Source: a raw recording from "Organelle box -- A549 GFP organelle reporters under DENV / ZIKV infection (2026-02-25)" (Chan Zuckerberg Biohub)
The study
Live A549 human lung adenocarcinoma cells, each well carrying one GFP organelle marker, were imaged in 3D every 6 h on a spinning-disk confocal, in two uninfected wells, one dengue-infected well and one Zika-infected well per marker.

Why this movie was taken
It is one of 9 dengue fields for GOLGA2, from a collection made to follow organelles and cell form during infection; nobody chose it for what it shows. Left panel: GFP-tagged GOLGA2, a Golgi marker, as the archive's maximum projection, which may not span the whole cell depth (gamma 0.7, fixed contrast; the brightest parts can saturate). Right panel: label-free phase of the same field, one plane. Scale 0.352 µm per pixel. There are only 4 frames, 0, 6, 12 and 18 h after the first; filming began a few hours after virus was added, exact delay and dose not given. No channel reports which cells are infected, and only a minority of cells on the plate appear to carry the tag. Cells can move, divide or detach unseen between frames. Bleaching, drift and focus are uncorrected. Fields of one well may overlap and are not independent replicates.

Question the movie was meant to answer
Do the Golgi marker's distribution and brightness, or the cells' shape and number, change over 18 h in a dengue-exposed well, and how does this compare with uninfected and Zika wells?

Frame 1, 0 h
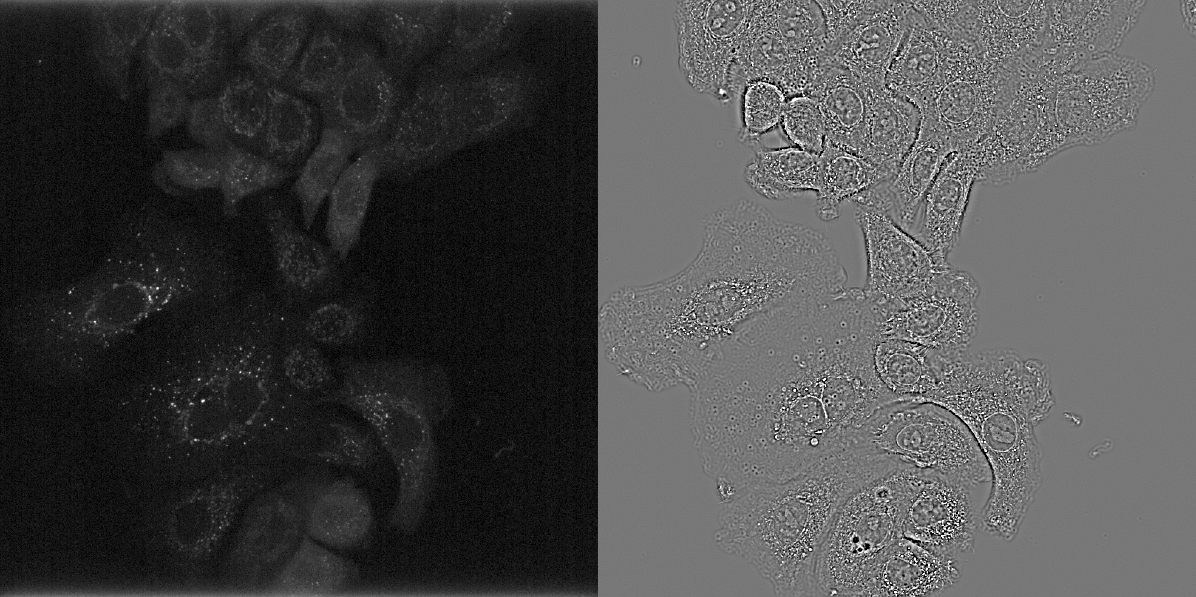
A549 cells grow here as an epithelial island with a looser chain of cells beside open substrate, and the experiment asks whether dengue reorganises their secretory pathway. GOLGA2 (GM130) is a matrix protein on the cis-Golgi face, where it helps capture vesicles arriving from the ER and, from other work, helps link stacks into a ribbon beside the nucleus. Dengue depends on this route: it replicates on ER membranes, buds into the ER, and its particles mature along the secretory route, where furin cleaves prM in the trans-Golgi network (PMC12670889).

At this first time point the cells are mostly spread and attached, with a few compact, phase-bright-edged ones at the island's margin. None shows a compact Golgi ribbon; in uninfected wells, clearly tagged cells carry a saturated juxtanuclear Golgi of roughly 20–120 µm², and nothing here approaches that. Probably no strongly tagged cell lies in this field. Two very large, flat cells, one apparently binucleate, carry bright puncta around the nucleus and out into the cytoplasm, plus a faint perinuclear rim. Many island cells already have dim perinuclear rings, and the compact cells mostly haze; such signal is common in untagged cells of every well and is probably largely autofluorescence. The giant-cell puncta could be weakly tagged, dispersed Golgi, but lysosomal autofluorescence is a serious alternative, and a giant multinucleate cell in an uninfected well carries similar scattered puncta. This pattern therefore cannot be attributed to dengue.

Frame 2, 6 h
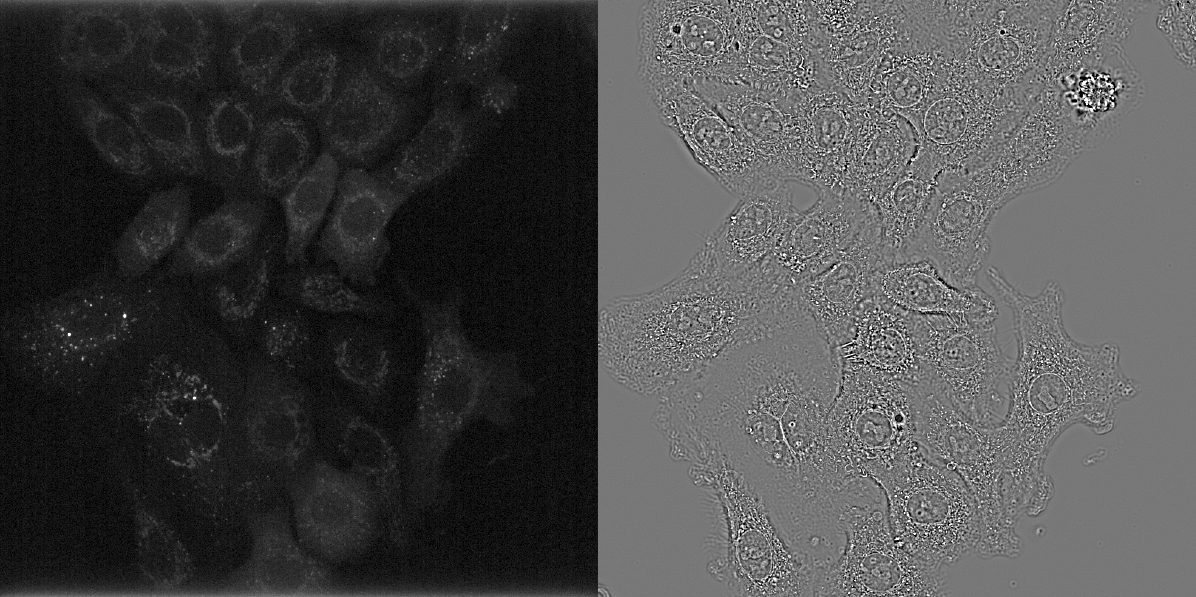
The binucleate giant cell has rearranged its labelled compartment. Many of the scattered puncta are gone from the outer cytoplasm, and brighter clumps and short curved strands now sit against its nuclei; the share of its punctate signal more than 15 µm from a nuclear centre falls from about 30% to 18% while the total hardly changes. Such strands resemble pieces of Golgi ribbon, which dynein gathers toward the centrosome, but they remain far dimmer than the Golgi of clearly tagged cells in uninfected wells, so weak tagging, lysosome clustering and a change in sampled depth all stay open. The other giant cell still holds discrete, dispersed puncta, so the two do not respond together.

Most neighbours show faint perinuclear rings or crescents. Many had them at the start; the rings are now clearer and more general, probably because compact cells have flattened. Weak autofluorescence could look the same.

The compact marginal cells are no longer evident, cells bridge more of the gap below the island, and the cell layer covers about 74% of the field, up from 64%. One cell beside open substrate extends broad, scalloped lamellipodia, a sign of active actin-driven spreading. At the island's edge a single cell has become a blebbed, phase-dense cluster, probably apoptotic. Another field of this dengue well has several corpses by this time, a Zika field has one and three uninfected fields have none, which hints at infection, but one death here cannot be assigned to dengue.

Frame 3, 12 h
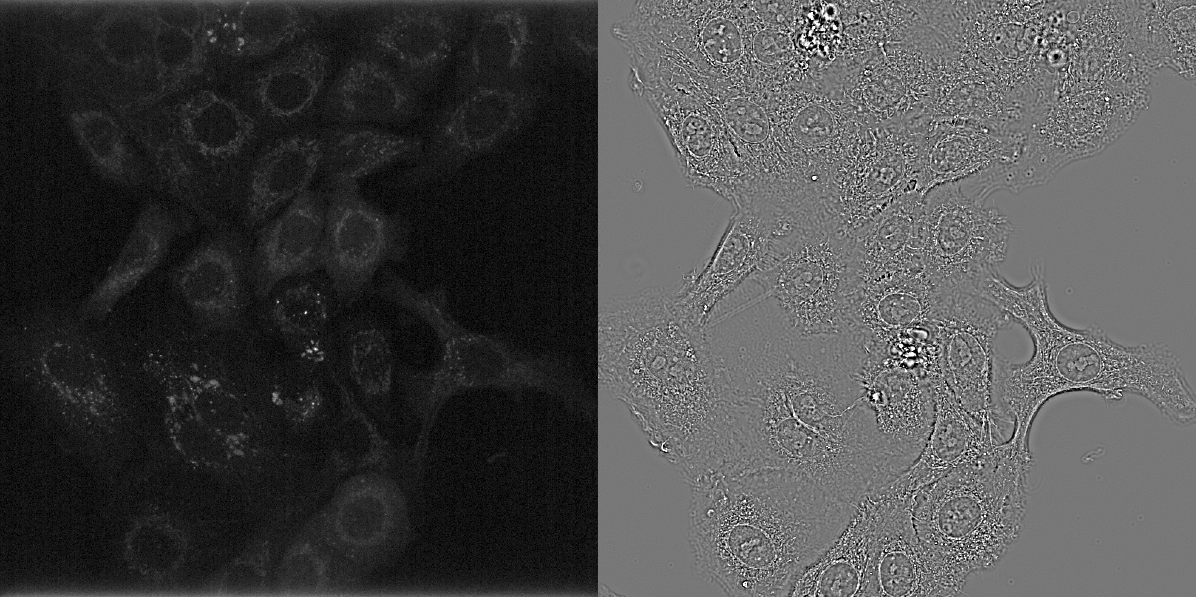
The binucleate giant cell keeps its labelled compartment around the nuclei, no closer in than at 6 h, but the thin curved strands have given way to thicker, separate clumps. Golgi elements coalescing or swelling would do this, as would lysosomes clustering or a change in sampled depth. The other giant cell has lost its bright scattered puncta and now holds finer grains beside its nucleus. Its punctate signal is about half of that at 6 h while the binucleate cell's is steady, so this is mainly loss or dimming, perhaps by sampled depth or turnover, and not clearly transport inward. General bleaching alone would not spare its neighbour.

Blebbed, probably apoptotic material now lies at two places in the island and among the small cells beside the binucleate giant, and some of it glows in the GOLGA2 channel. Bright clumps are therefore not uniquely Golgi. A small neighbour carries a bright, phase-dense inclusion at its edge, so it may be holding or engulfing a fragment.

The spreading cell has withdrawn most of its scalloped lamellipodia into a star shape with concave edges, consistent with actomyosin pulling between adhesions, while one broad process still extends outward. Most neighbours keep faint perinuclear rings, but untagged cells in uninfected and Zika wells have these too, so the rings cannot rule Golgi dispersal in or out. Dengue remains unproven as a cause.

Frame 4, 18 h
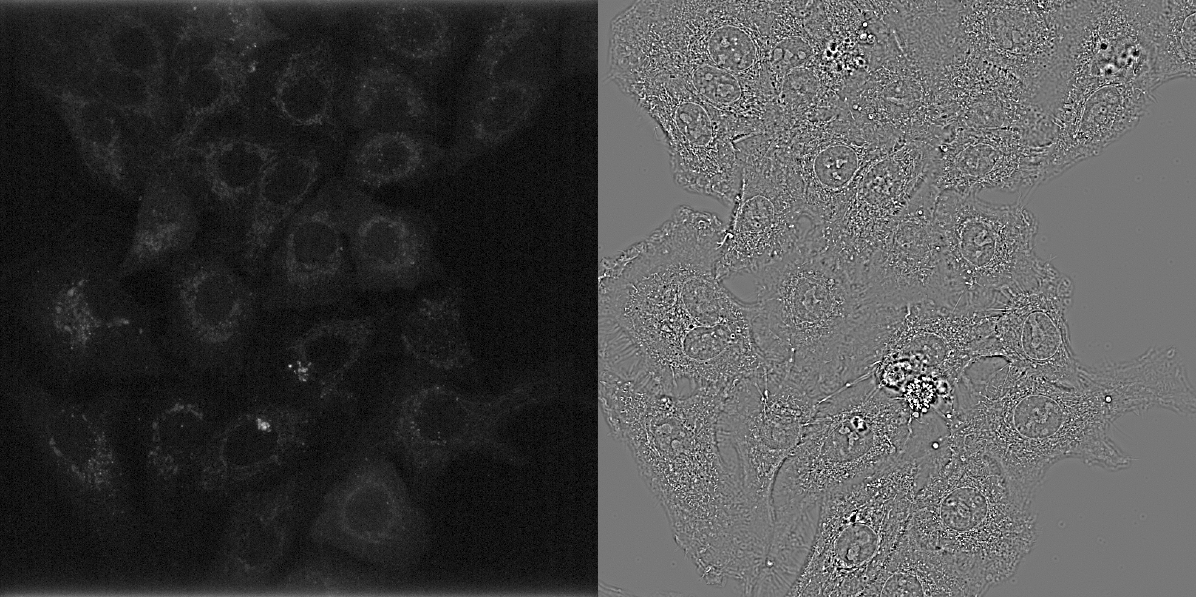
The more brightly punctate cells now hold GOLGA2-channel signal close to their nuclei. A binucleate cell at the left margin packs it into a reticulated patch on one side, with a strand reaching between its nuclei; nearby cells carry curved perinuclear chains. This resembles Golgi gathered by dynein near a centrosome, though lysosomes would cluster similarly, and all of it stays well below the saturated, compact Golgi of tagged cells in uninfected and Zika wells. The cells have rearranged too much to say which is the earlier binucleate giant; the marginal binucleate cell could equally be the other giant, and migration or unseen division could explain the smaller cells nearby.

The brightest clump, about 9 µm², coincides with phase-dense inclusions over or beside one cell's nucleus. A similar bright inclusion sat at a small cell's edge close by at 12 h, so that cell may have taken it in as apoptotic remains, although an adherent fragment is possible. Blebbed material persists in the island and has grown into a larger mass among the central cells, suggesting a further death.

The star-shaped cell has filled its concave sides and broadened against its neighbours, keeping outward processes, so its contraction was temporary. Most cells retain faint perinuclear rings. About 30 intact nuclei remain, much as at the start, and the layer now covers about 83% of the field. With no clearly tagged cell here, the absence of visible Golgi dispersal says little about dengue.

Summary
A549 cells run a secretory pathway in which GOLGA2 helps hold cis-Golgi membranes together. From other work, dengue particles mature through this same route. Probably no strongly tagged cell lies in this field, because tagged cells in uninfected wells have a saturated, compact juxtanuclear Golgi and none is seen here. At 0 h two giant flat cells, one apparently binucleate, scatter bright puncta through their cytoplasm, while many other cells show dim perinuclear rings and some only haze. By 6 h the binucleate giant has its label in curved strands by the nuclei; the other giant's puncta stay dispersed. At 12 h those strands have become separate clumps, and the other giant has lost about half its punctate signal. By 18 h the more brightly punctate cells hold perinuclear patches or chains, which fits weakly tagged Golgi or lysosomes. Meanwhile the epithelium spreads, from about 64% to 83% of the field. A marginal cell spreads at 6 h, pulls into a star by 12 h and broadens by 18 h. Blebbed, probably apoptotic material appears at 6 h, then at three sites at 12 and 18 h, without widespread loss.

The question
The movie answers this only partly. Distribution changes in two giant cells, from scattered puncta (0 h) to strands (6 h) and clumps (12 h) in one and by loss of puncta in the other, and identity is lost by 18 h. Most other cells change little: faint rings are present from the start and become clearer, and their dim signal falls by roughly a quarter. It also falls in a Zika field and, less, in two of three uninfected fields, so bleaching, flattening or focus may explain it. Cell shapes change clearly, and about 30 intact nuclei are present at every time. For comparison, uninfected and Zika fields keep compact Golgis in most tagged cells and rings in untagged ones, and an uninfected giant cell has similar scattered puncta, so these patterns need no dengue. Corpses appear here, abundantly in another field of the same dengue well, occasionally in a Zika field, and in none of three uninfected fields. That suggests infection-linked death, but with one dengue well and infected cells unmarked it is not proven. Any dengue effect on the Golgi cannot be judged from this field.

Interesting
1. The binucleate giant's outlying signal falls from about 30% to 18% by 6 h and stays there, at constant total, while an uninfected giant's puncta stay spread for 18 h. This could be Golgi recovery, lysosome clustering or sampled depth. Confidence is moderate for the redistribution, low for its identity, very low for dengue. Test with a trans-Golgi marker, LysoTracker, parental untagged cells and frequent full-depth imaging.

2. Phase-dense inclusions lie inside or upon a cell at 18 h and coincide with the brightest GOLGA2-channel clump; a similar inclusion sat at a nearby cell's edge at 12 h. Epithelial neighbours may be clearing apoptotic remains, which could carry viral material. Confidence is moderate for uptake and very low for a viral role. Test with a pH-sensitive corpse label, annexin V, caspase-3 and dengue NS1 or E staining.

3. The two giant cells' broad territory at 0–6 h holds smaller cells by 18 h, with a binucleate one at the left margin that may be a former giant. Migration, contraction or division of polyploid cells could explain this. Confidence is moderate that the territory is repartitioned, low for division. Test with nuclear and membrane labels every 10 minutes, plus DNA-content measurement, in infected and uninfected wells.

